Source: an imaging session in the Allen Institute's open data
# Somatostatin cells in a passively viewing mouse: modestly driven by familiar images, roused by running, film and brief arousals

Before the first picture appeared, this mouse sat still in front of a grey screen, and its somatostatin (Sst) interneurons were already busy. Roughly every eight or nine seconds a group of them burst together across two visual areas, and the pupil briefly widened. The familiar pictures that followed drove the same population only modestly. Running more than tripled its activity. A film raised activity in the picture-responsive cells almost fivefold without any running, and running then had a much smaller proportional effect. Meanwhile three or four cells did the opposite of the rest: pictures suppressed them, and they climbed when one failed to appear.

Sst activity in this cortex therefore had no single level or meaning. It depended on the stimulus, on the animal's state and on which cell one looked at.

## The cells and the experiment

Other work has established the outline of the circuit. Sst cells inhibit mainly the dendrites of pyramidal neurons. They are excited by nearby pyramidal cells through synapses that strengthen during sustained firing (reviewed by Yavorska and Wehr, 2016). They also inhibit, and are inhibited by, interneurons that express vasoactive intestinal peptide (VIP), and the two classes favour opposite ends of the contrast range (Millman et al., 2020). An Sst cell thus reports how strongly its neighbourhood is being driven, and feeds that back as inhibition.

Here 60 Sst cells were imaged together for 75 minutes in one adult female mouse, about 11 times a second, with the calcium indicator GCaMP6f. Twenty-five lay in primary visual cortex (V1), at nominal depths of 75 and 225 µm. Thirty-five lay in the neighbouring lateromedial area (LM), at 150 and 225 µm. Activity is given as ΔF/F, the fractional rise in a cell's brightness after the glow of surrounding fibres is removed; its ratios are not firing-rate ratios. Over the session about a third of the cells brightened markedly and a third dimmed, probably because the focus drifted.

The mouse had been trained to lick when a repeatedly flashed photograph changed, and had seen the same eight photographs in 66 earlier sessions. This was its first passive session, with no spout and no reward. For an hour, images appeared for 250 ms every 750 ms, with 356 changes of image and 202 omitted flashes. Five minutes of grey screen came before and after, and ten repeats of a 30-second film closed the session. The mouse ran for only 11% of the image hour, in 48 bouts of typically ten seconds.

The basic visual response was conventional. Flashes excited 43 of the 60 cells, 19 in V1 and 24 in LM, called the image-driven cells below. Their signal reached half height in 100 to 150 ms. All but one distinguished among the images, and a typical cell gave more than half its best response to three of the eight. The whole population identified the image on 86% of held-out flashes in the still mouse, against 12% with shuffled labels.

## Running doubles the image response, and a wide pupil does not

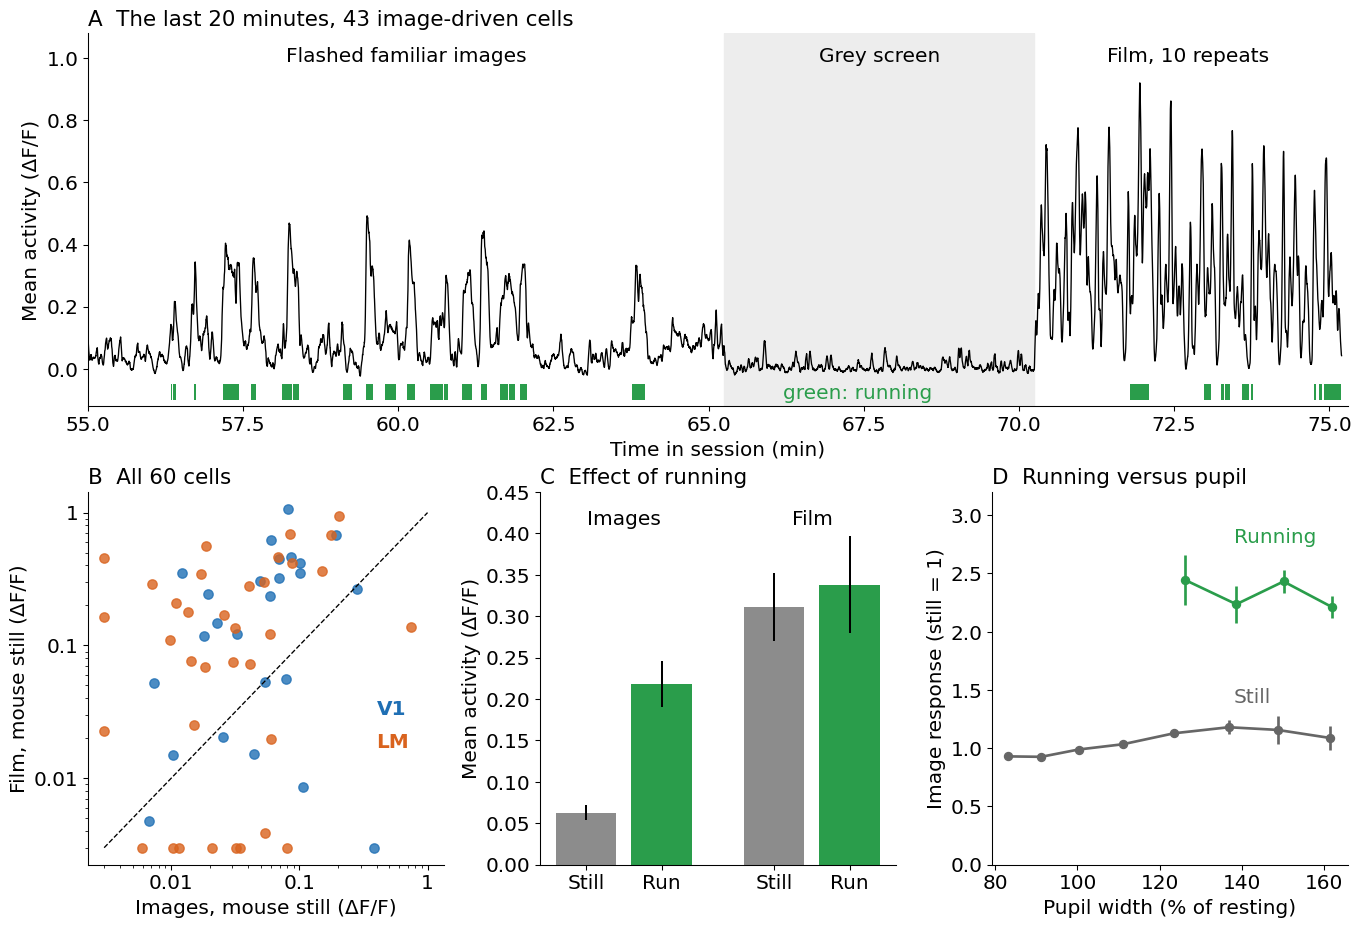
During the images, every large rise in population activity in panel A sits above a bout of running. The rise evoked by each flash grew from 0.05 to 0.11 ΔF/F when the mouse ran. It grew in 38 of the 43 image-driven cells, significantly in 32, and about equally in V1 and LM. Activity also stayed higher between flashes, so its average level rose 3.5-fold (panel C).

The effect behaved like a switch. A walk at 3 to 6 cm/s gave the same 2.4-fold response as a run above 14 cm/s. General arousal, as read from the pupil, did not account for it (panel D). At similarly wide pupils, responses were 2.4 times their usual size if the mouse was running and only 1.2 times if it was still. When the mouse stopped, the extra Sst activity halved in 0.8 s, while the pupil took about 3 s to come halfway back.

The eyes shifted during running, but the response still doubled when gaze was in its resting range. The boost appeared in every ten-minute stretch of the hour. Most of it needed the picture. When a flash was omitted during a run, V1 activity fell almost to rest, while LM kept about 30% of its usual peak.

This agrees with reports that locomotion excites Sst cells during visual stimulation but has little such effect in darkness (Pakan et al., 2016; Dipoppa et al., 2018). The probable mechanism is that running raises the visual responses of pyramidal cells, and Sst cells inherit the increase. A simple scheme in which running recruits VIP cells to silence Sst cells does not describe this population.

## A film drives the cells harder, and running then counts for less

In the still mouse, the image-driven cells averaged 0.30 ΔF/F during the film and 0.06 during the flashed images. Of all 60 cells, 42 were more active in the film (panel B, where the faintest values sit at the axis limits). Twelve cells that were almost silent while the still mouse watched the images, below 0.025, averaged more than 0.1 in the film. Drift does not explain this, since they averaged only 0.02 even in the last ten minutes of images.

The film response followed the scenes closely. In 35 cells the time course correlated above 0.5 between repeats, where chance rarely exceeded 0.11. Pupil size does not explain the film's advantage: at matched pupils the levels were 0.28 and 0.07. Time on screen could explain much of it. The photographs were present only a third of the time, and per second of picture the film gave about 1.6 times as much signal.

Running raised film activity only 1.1-fold, compared with the same scenes viewed at rest. V1 cells gained 27% and LM cells lost 9%. The evidence is thin, just 58 seconds of running in four repeats, which gave ratios of 1.5, 0.9, 1.0 and 0.9. Yet during the images, nine bouts in ten gave a ratio of 1.9 or more. A saturated indicator is unlikely to be the whole answer, because even weakly driven moments of the film gained only about 40%.

For four-fifths of that running, however, the eyes had shifted, so the cells saw different parts of each scene. In the remaining 11 seconds activity rose 1.5-fold, by about as much ΔF/F as running added during the images. The proportional effect of running therefore shrank, but its absolute effect may not have.

Continuous moving scenes should suit synapses that strengthen with sustained input, which may add to the film's power. A guess is that running and the film both lift the local circuit out of the same weakly driven state. The film also differs from the photographs in content and in not being part of the trained task, and this session cannot separate those factors.

## On a grey screen, V1 and LM burst together

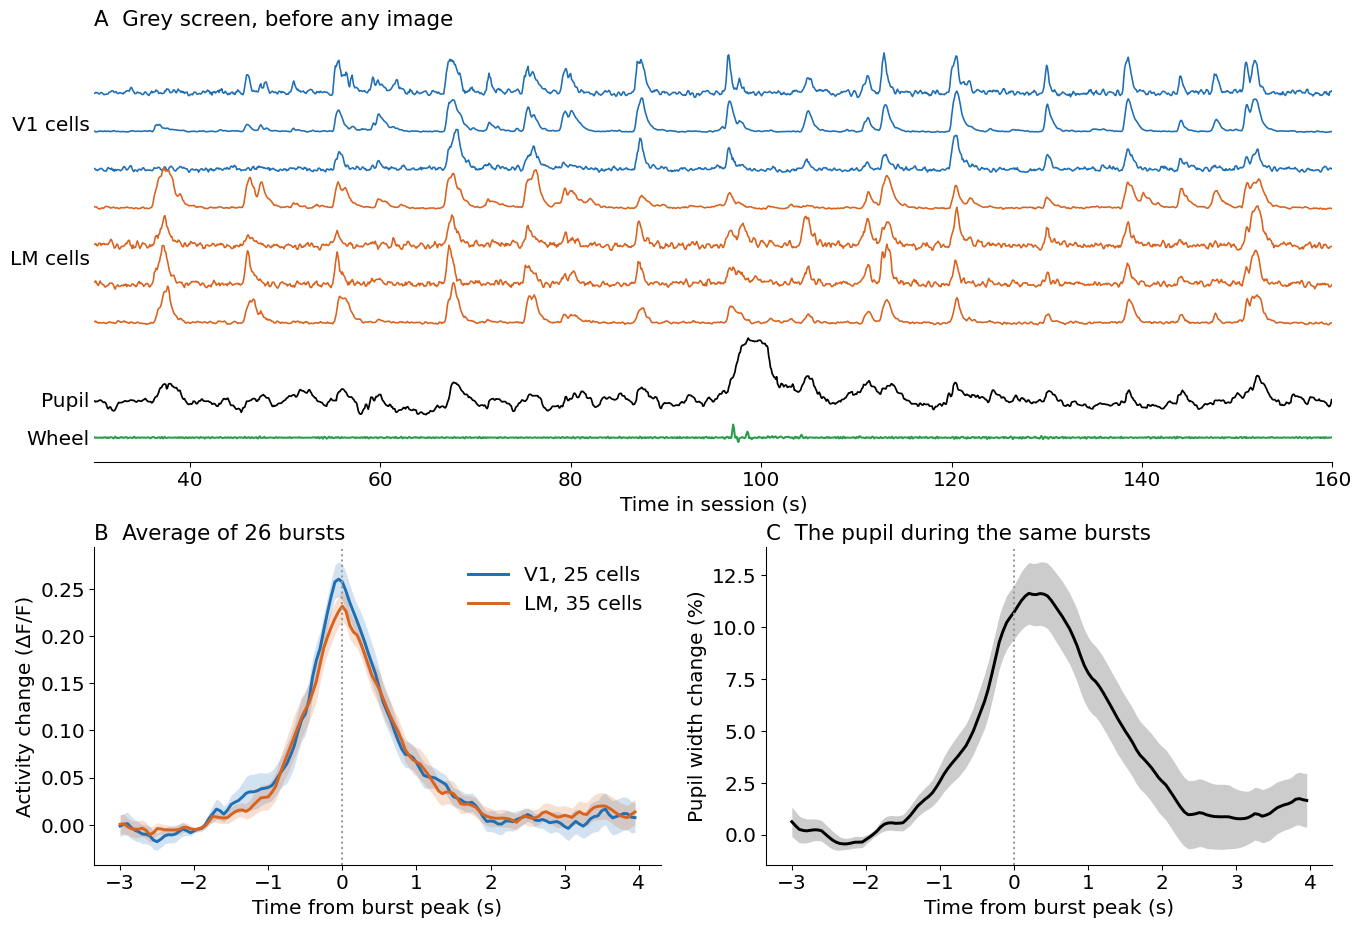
The opening five minutes held 26 bursts in which at least eight cells were active at once. The same cells, shifted in time against each other, produced one or two. Bursts lasted about 1.5 s and came at a median interval of 8.5 s. About 15 cells were active at a typical peak, and 29 took part consistently, 11 in V1 and 18 in LM.

The two areas acted almost as one. Their average activity correlated at 0.84, against less than 0.15 by chance, and neither led by as much as a tenth of a second. For some cells these events outdid any photograph. One V1 cell reached 2.2 ΔF/F in an average burst, seven times its peak for its best image in the still mouse.

The pupil widened in 25 of the 26 bursts, by about 12% on average, and peaked about 0.3 s after the cells. The wheel moved in only one burst, the eye jumped in only one, and there were no blinks. The brain moved scarcely more than at other times. Whisking or other small movements could still have accompanied the bursts.

The bursts were weaker an hour later. In the second grey period only three reached eight cells, although small pupil dilations were about as frequent as before (64 against 69). About 20 events still recruited five cells or more, and V1 and LM correlated at 0.53. Part of the loss was probably optical, because half the bursting cells had dimmed markedly. But each dilation also brought only about 60% as much activity in those that stayed bright, and a third as much in the surrounding Sst fibres, whose glow should depend less on focus.

Brief dilations in quiet mice are known to track activity in noradrenergic axons in cortex, while the long dilations of running go with sustained cholinergic activity (Reimer et al., 2016). A brief arousal signal reaching both areas at once is therefore a likely trigger. The pupil was 36% wider in the second grey period, so one guess is that such signals recruit Sst cells best from a state of low arousal. Adaptation after an hour of images is an equally open explanation.

## The same arousals continue beneath the images

While the still mouse watched the images, Sst cells fluctuated together from flash to flash. After allowing for the image shown, pairs of image-driven cells correlated at 0.13 within an area and 0.08 between areas. Within an area, cells with similar image preferences shared more. Distance within a field of view made no detectable difference.

Part of this shared activity was a faint version of the bursts. The population followed whether the pupil had just widened (correlation 0.30) much better than it followed the pupil's slowly varying size (0.07). The cells that rose most with these dilations were largely those that had burst most on the grey screen, with a rank correlation of 0.73 across cells.

Brief arousal acted differently from running. It lifted the background without enlarging the response to the flash, which was about 0.9 of its usual size just after the largest dilations. Accounting for the pupil also left most of the pairwise correlation in place, at 0.12 within areas and 0.06 between them. The remainder probably comes from shared pyramidal input. The cells thus seem to receive at least two state signals: a brief one that adds activity and a running-linked one that amplifies vision.

## A few cells fill the gaps, and one stirs before running

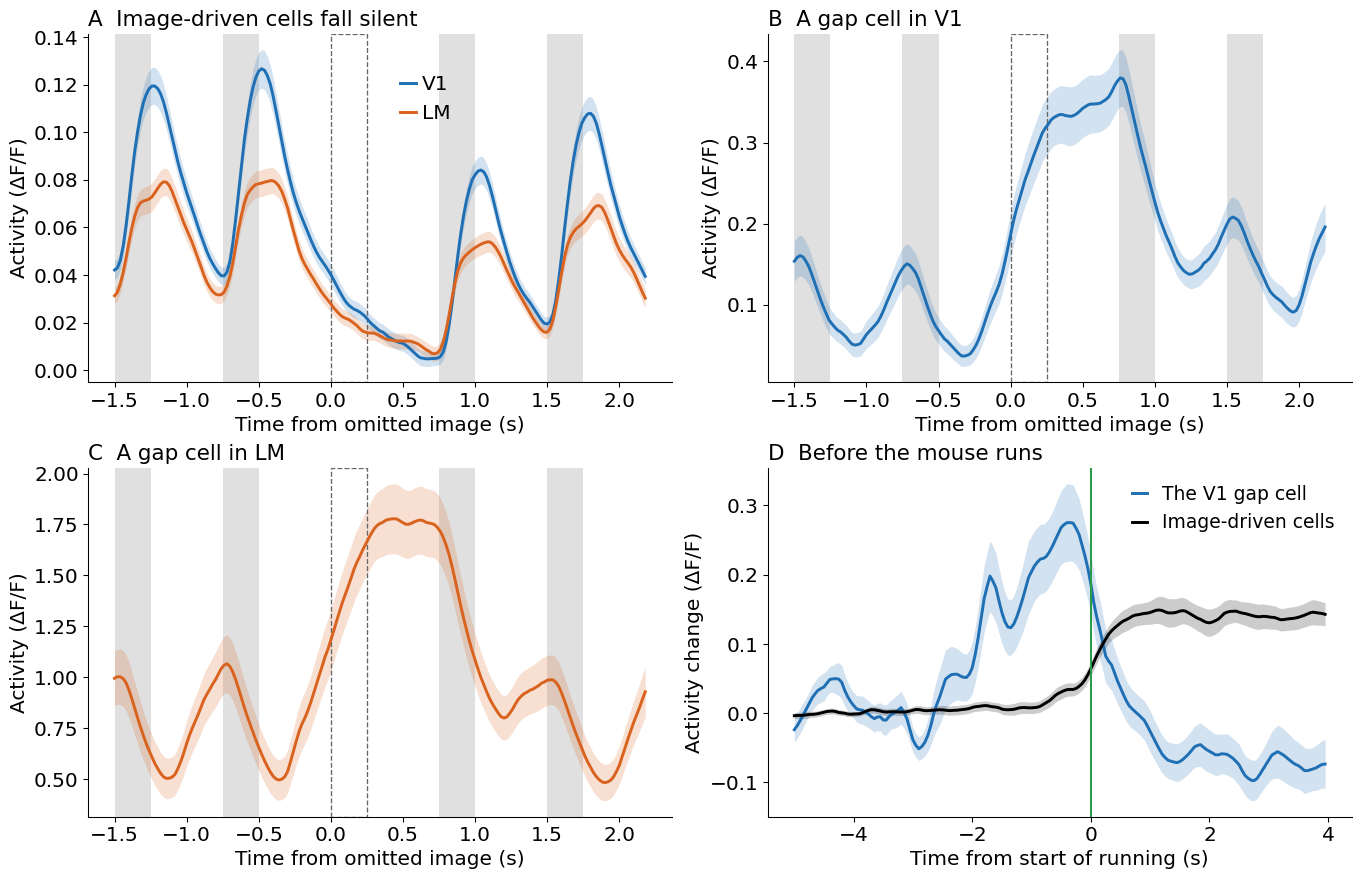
When a flash was omitted, the image-driven cells simply decayed toward rest (panel A; grey bars mark images and the dashed box the missing one). None rose significantly. Four other cells, two in each area, ran in the opposite phase. Each image pushed them down to a low about 0.4 s after its onset, and they climbed again through the grey interval. When the next image failed to come they kept climbing, to two or three times the level that followed a normal flash (panels B and C).

These gap cells may be only three neurons. The two in V1 were strongly correlated (0.62), and one of them looks like a dendritic branch that could belong to the other. Still, the pattern occurred in both areas. The gap cells fluctuated together, all joined the grey-screen bursts, and as a group they followed brief pupil dilations more closely than the image-driven cells did (0.47 against 0.30). Their rise was absent in the 24 omissions that fell during running.

The clearer V1 gap cell also became active before the mouse moved (panel D). It began to rise about two seconds before the wheel turned, was raised before 36 of 45 starts from rest, and dropped below baseline once running was under way. The image-driven cells stirred only in the last half second or so. The early rise probably reflects arousal more than a motor command. The pupil was already widening at that time, and only 6% of this cell's large events were followed by a run.

Suppression by familiar images, with a ramp through omissions, is the known signature of VIP cells in this task (Garrett et al., 2020). The likeness is partial, since running typically excites VIP cells but nearly silenced three of the four gap cells. The pattern is rare but known in Sst cells: in another visual area, 2 to 7% were inhibited by repeated stimuli and ramped up between them, even in naive mice (Huang et al., 2026). The gap cells need not be predicting the image, because their rise begins before it is due and just continues.

Release from image-driven inhibition is the simplest mechanism. Against a direct role for the recorded neighbours, the gap cells were not weaker on flashes when the image-driven cells were stronger (mean pair correlation 0.04). They could be a distinct Sst subtype, or another kind of interneuron. This mouse line also labels some fast-spiking cells, at least 2 to 3% of labelled cells in upper V1 (Hu et al., 2013).

## After a change, the response builds before it fades

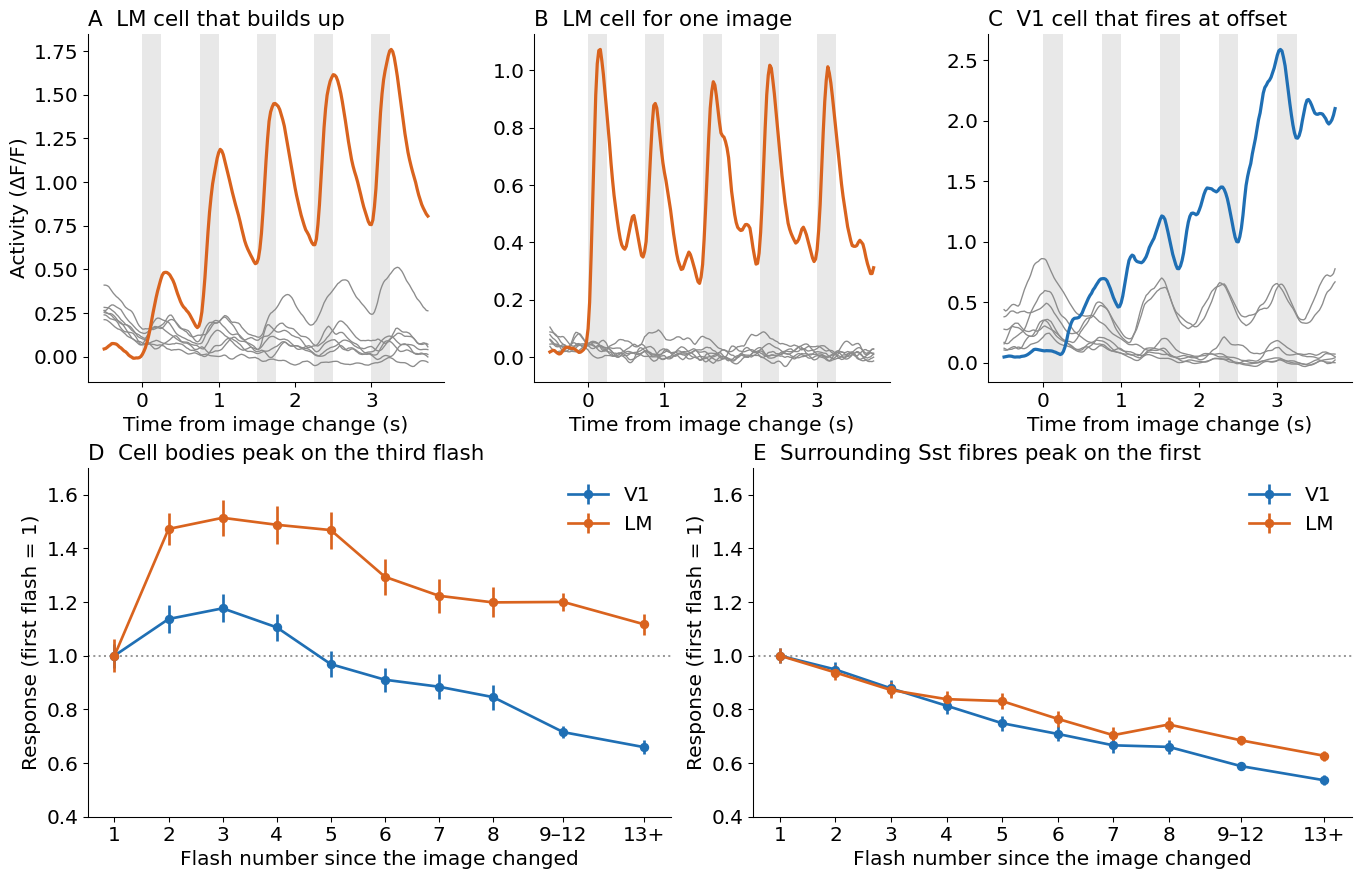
The image change was the event this mouse had been trained to report, yet it was not the flash that drove the Sst cell bodies most. In the still mouse, the response to the third flash of a new image was 30% larger than the response to the first: 18% in V1 and 51% in LM (panel D). One LM cell nearly doubled its response between the first and second flash (panel A; the best image is coloured and the other seven are grey).

A slower decline followed. From the thirteenth flash on, responses were 44% below their third-flash peak in V1 and 26% below it in LM. The decline held within single runs of one image, so it was not drift across the session. In V1, though not LM, a change therefore lifted the response by about half over the adapted flash before it.

Facilitating synapses riding on an adapting input could produce this rise and fall, and would make dendritic inhibition peak a second or two after the change. One observation argues for caution. The surrounding mesh of labelled fibres responded most to the first flash and declined steadily (panel E). If that glow is left in the cell signals, the build-up shrinks to 15%, whereas the later decline is unchanged. The indicator also responds more strongly when calcium is already raised. The slow adaptation is therefore secure, while the early build-up may partly reflect calcium in the cell body and not extra spikes.

## Some Sst cells are narrow specialists

Cells that pool many pyramidal neighbours might be expected to respond to almost anything, but several did not. One LM cell averaged 0.52 ΔF/F for a single photograph and less than 0.04 for each of the other seven (panel B). It responded fully to the very first flash and ignored the film. A shallow V1 cell was nearly as exclusive for another photograph, at 0.29 against 0.03 or less, and it too ignored the film.

A large cell in the same shallow V1 field responded to a picture's disappearance (panel C). It stayed quiet through the first flash of its preferred image and rose as soon as the screen went grey. It then dipped during each later flash and climbed in each interval, averaging 1.8 ΔF/F. Unlike the gap cells, it was strongly selective and did not rise at omissions, so it needed the image to come and then go.

Another LM cell fired after some jumps of the eye, perhaps because the scene shifted on the retina. Of its 42 large events, 25 came about 0.3 s after a jump, in windows covering 4% of the session. These included all its events at the start of wheel movement.

Such cells may draw on a small, similarly tuned set of pyramidal partners, or they may not be typical Sst cells at all. Fine molecular subtypes of interneuron are known to differ in how they follow brain state (Bugeon et al., 2022), but no cell here was identified beyond its genetic label.

## What this session adds

In this one mouse, an hour of familiar images at rest showed only a small part of what the Sst population could do. Running, a film and brief spontaneous arousals each recruited it, and in different ways. Pyramidal and VIP cells were not recorded, so the routes proposed here remain inferences. The results most worth seeking in other animals are the two-area bursts, the smaller running gain during a film, and the few Sst-labelled cells that fill the gaps between images.

